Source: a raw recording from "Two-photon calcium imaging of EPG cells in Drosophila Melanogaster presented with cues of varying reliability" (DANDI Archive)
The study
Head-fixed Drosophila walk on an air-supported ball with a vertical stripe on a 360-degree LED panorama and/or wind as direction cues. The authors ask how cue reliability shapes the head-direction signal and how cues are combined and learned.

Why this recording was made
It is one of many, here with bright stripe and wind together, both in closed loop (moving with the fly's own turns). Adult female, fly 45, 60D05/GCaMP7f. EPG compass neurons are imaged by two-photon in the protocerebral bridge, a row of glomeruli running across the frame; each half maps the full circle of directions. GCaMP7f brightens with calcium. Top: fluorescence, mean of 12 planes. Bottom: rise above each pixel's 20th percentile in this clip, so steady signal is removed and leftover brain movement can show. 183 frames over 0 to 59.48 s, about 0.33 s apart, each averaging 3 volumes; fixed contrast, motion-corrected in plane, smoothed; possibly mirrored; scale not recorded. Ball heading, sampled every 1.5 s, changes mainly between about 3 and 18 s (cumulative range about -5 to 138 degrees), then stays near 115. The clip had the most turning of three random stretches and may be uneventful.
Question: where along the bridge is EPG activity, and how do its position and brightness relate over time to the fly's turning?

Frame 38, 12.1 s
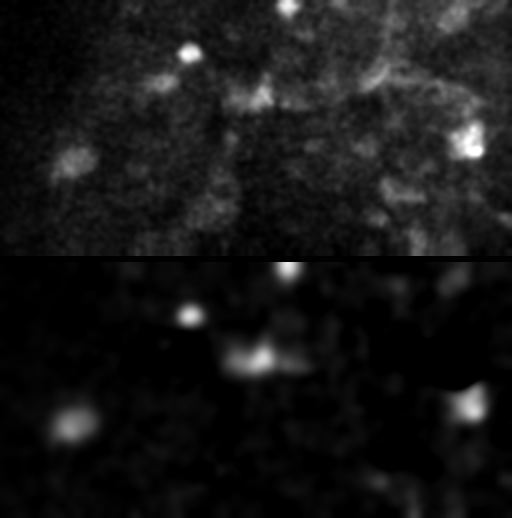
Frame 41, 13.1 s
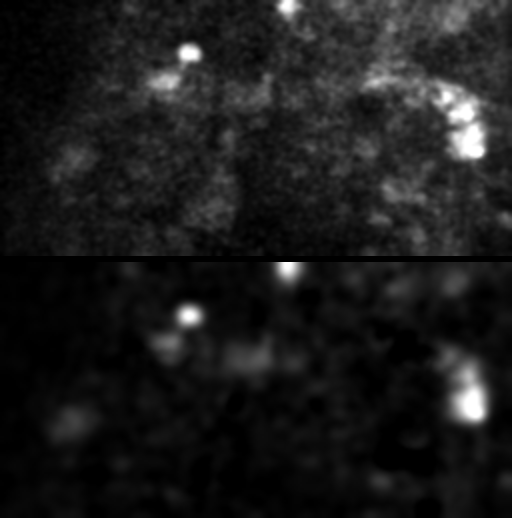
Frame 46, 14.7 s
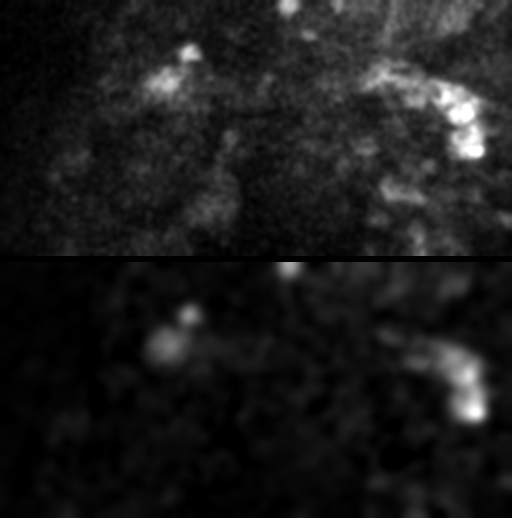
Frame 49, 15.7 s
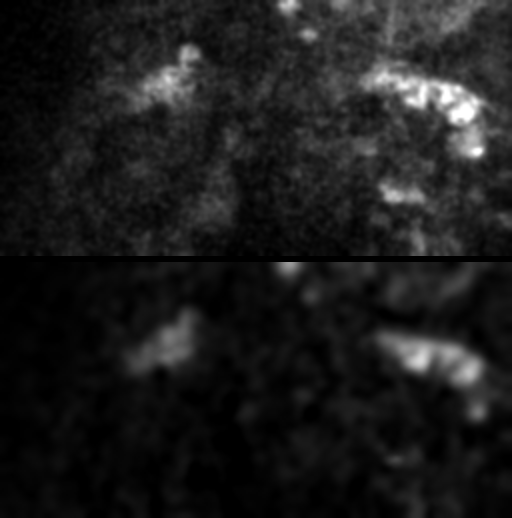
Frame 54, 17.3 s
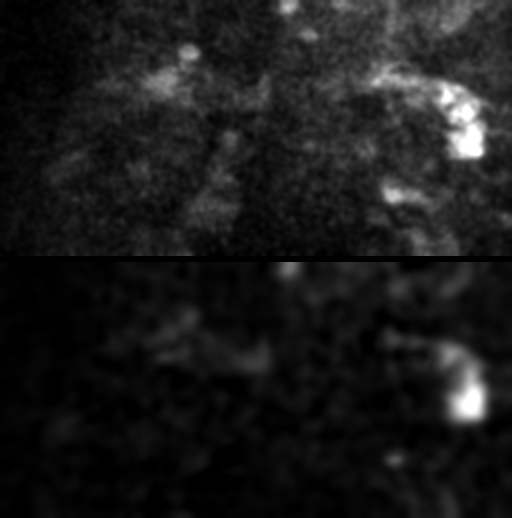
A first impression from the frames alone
The same bump position serves two ball headings, and nearby headings give different positions: the compass offset seems to change around the third crossing. Seen: with the ball at 102-105 deg (9-10.5 s) the bump sits in the brighter half's outermost glomerulus and its neighbour. With the ball at about 115 deg (after 21 s) it sits in the second and third glomeruli plus the inner flank, roughly 50-60 deg further on. With the ball at 133-138 deg (15-16.5 s) it already lies near that same final position. A constant gain above one cannot map both 138 and 115 deg to one place, so the offset between compass and world probably changed between about 12 and 18 s, even though both closed-loop cues were present. Inference: a cue-anchored compass should return to the same place for the same heading. A remap, cue re-weighting or a disagreement between cues would be directly relevant to cue learning.

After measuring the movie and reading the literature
Fly compass bump and heading fall out of step
In one fly the compass activity moved 60 to 100 degrees more than the fly turned within 20 seconds, but similar slips appear in most of the other movies, and no sudden remap at the proposed moment was shown.

The decisive test could not be run: ball heading is known only every 1.5 s and the logged stripe and wind positions are not available. The clip also contains no pair of steady moments at the same heading with a turn between them. What follows is therefore about nearby headings, in one clip of one fly.

Compass (EPG) neurons carry one bump in each half of the bridge. With eight glomeruli per half, the bump moves steadily one way as heading rises, and the two halves agree. The first reader's basic mismatch is there. Headings of 133-138 and 115 degrees put the bump at -80 to -91 and -91 to -93, although the fly differed by about 20 degrees; headings of 102-105 put it at -64.

The size is smaller than reported. From 105 to 115 the bump moves 27-29 degrees, not 50-60, and about 10 are expected. The unsaturated left half gives about 20, the partly saturated right half 37-41. The excess is below one anatomical step.

The timing is not supported. The offset falls from about 106 near the start to about 40 by 9 s and 22 by 21 s. Most of that precedes the proposed 12-18 s. A step at 12.5 s leaves 28.5 degrees of residual, against 13.4 for one near 7 s. But steady headings were only near 0 and above 100, so a slide over time and a gain above one are not cleanly separated. A mismatch between headings 41 and 43, which I first took as clear, ranges from 54 to 14 degrees with the assumed lag, and I withdraw it.

Other movies show the same looseness. Using steady moments only, offset changes of at least 85 degrees within 20 s occur in 4 of 5, one of them poorly tracked. Same-heading differences have medians of 14, 7, 16 and 26 degrees in the 4 movies with pairs; one movie was fairly stable.

Could processing cause it? Averaging three volumes and twelve planes blurs fast transitions and saturation flattens R8. These may create much of the 105/115 excess, but not a 60-degree change between plateaus lasting 1-3 s. The excerpt was picked for most turning, which favours slips.

The protocol matches the 800-s block with aligned cues and no described shift. The nearest paper opened, PMC5440168, reports drift and low-frequency shifts in darkness; the source paper uses offset variance as its measure.

Seen: position and heading fall out of step. Untested: why. I favour ordinary loose anchoring (60%), then gain (20%); a conflict-driven remap at the third crossing is unlikely (4%).

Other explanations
1. Constant bump gain near 1.5. For: slope -1.5; RMS drops from 34 to 22.5°; accounts for much of the fall between headings 0 and 103. Against: 133-138 and 115 still share a position; the same fly's other movie fits best at gain 1. About 20% as the main cause.

2. Sampling and measurement. For: heading every 1.5 s; calcium lag; 0.33-s averaging; R8 saturation; coarse glomeruli; halves disagree on the 105-to-115 shift; the 41/43 mismatch depends on lag. Against: the 0-to-9 s fall of about 60° and the shared 135/115 position survive lags 0-0.6 s, and stationary phase changes little with baseline. About 12% for the whole effect, more likely for the excess at 105 versus 115.

3. Discrete remap or cue conflict at 12-18 s. For: 135 and 115 share a position. Against: a step at 12.5 s fits poorly; most of the fall is earlier. About 4%.

4. Programmed 120° cue shift: belongs to the 45-minute protocol; this file's 7344 volumes at 9.18/s equal the 800-s aligned-cue block. Under 1%.

5. Ball heading differs from actual cue position. Untestable; about 3%.

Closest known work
Nearest: PMC5440168 (opened, passages). Same: EPG bump tracks ball heading with drift and larger low-frequency shifts. Differs: that passage concerns darkness; here stripe and wind were on.

PMC12321575 (opened, in parts): same dataset; scores offset variance with both cues. Differs: no slide within a minute found in the text read.

PMC9729112 (opened, passages): slow EPG representational drift in controls over long intervals. Differs: about 20 s here.

PMC12724720 (opened, passages, preprint): offset consistent in closed loop, variable in darkness; some flies remap between trials. Differs: change within one closed-loop minute.

PMC10060160: abstract only; head-direction drift and reorientation.

Left as new: at most the short timescale with two agreeing cues, in one clip, not separated from gain.

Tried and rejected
- Step at the third crossing: poorer than a step near 7 s or a slide.
- Constant gain alone: leaves 22.5° RMS.
- Lags -0.6 to +1.4 s: best at gain 1 still leaves 29-35° SD, at 0.8 s.
- 41/43 as a clean same-heading pair: withdrawn, 14-54° depending on lag.
- All-sample repeat count (5 of 5): replaced by the steady-sample test.
- Four baselines, three weightings: same order of plateau positions.
- Drift while standing after about 20 s: none seen.

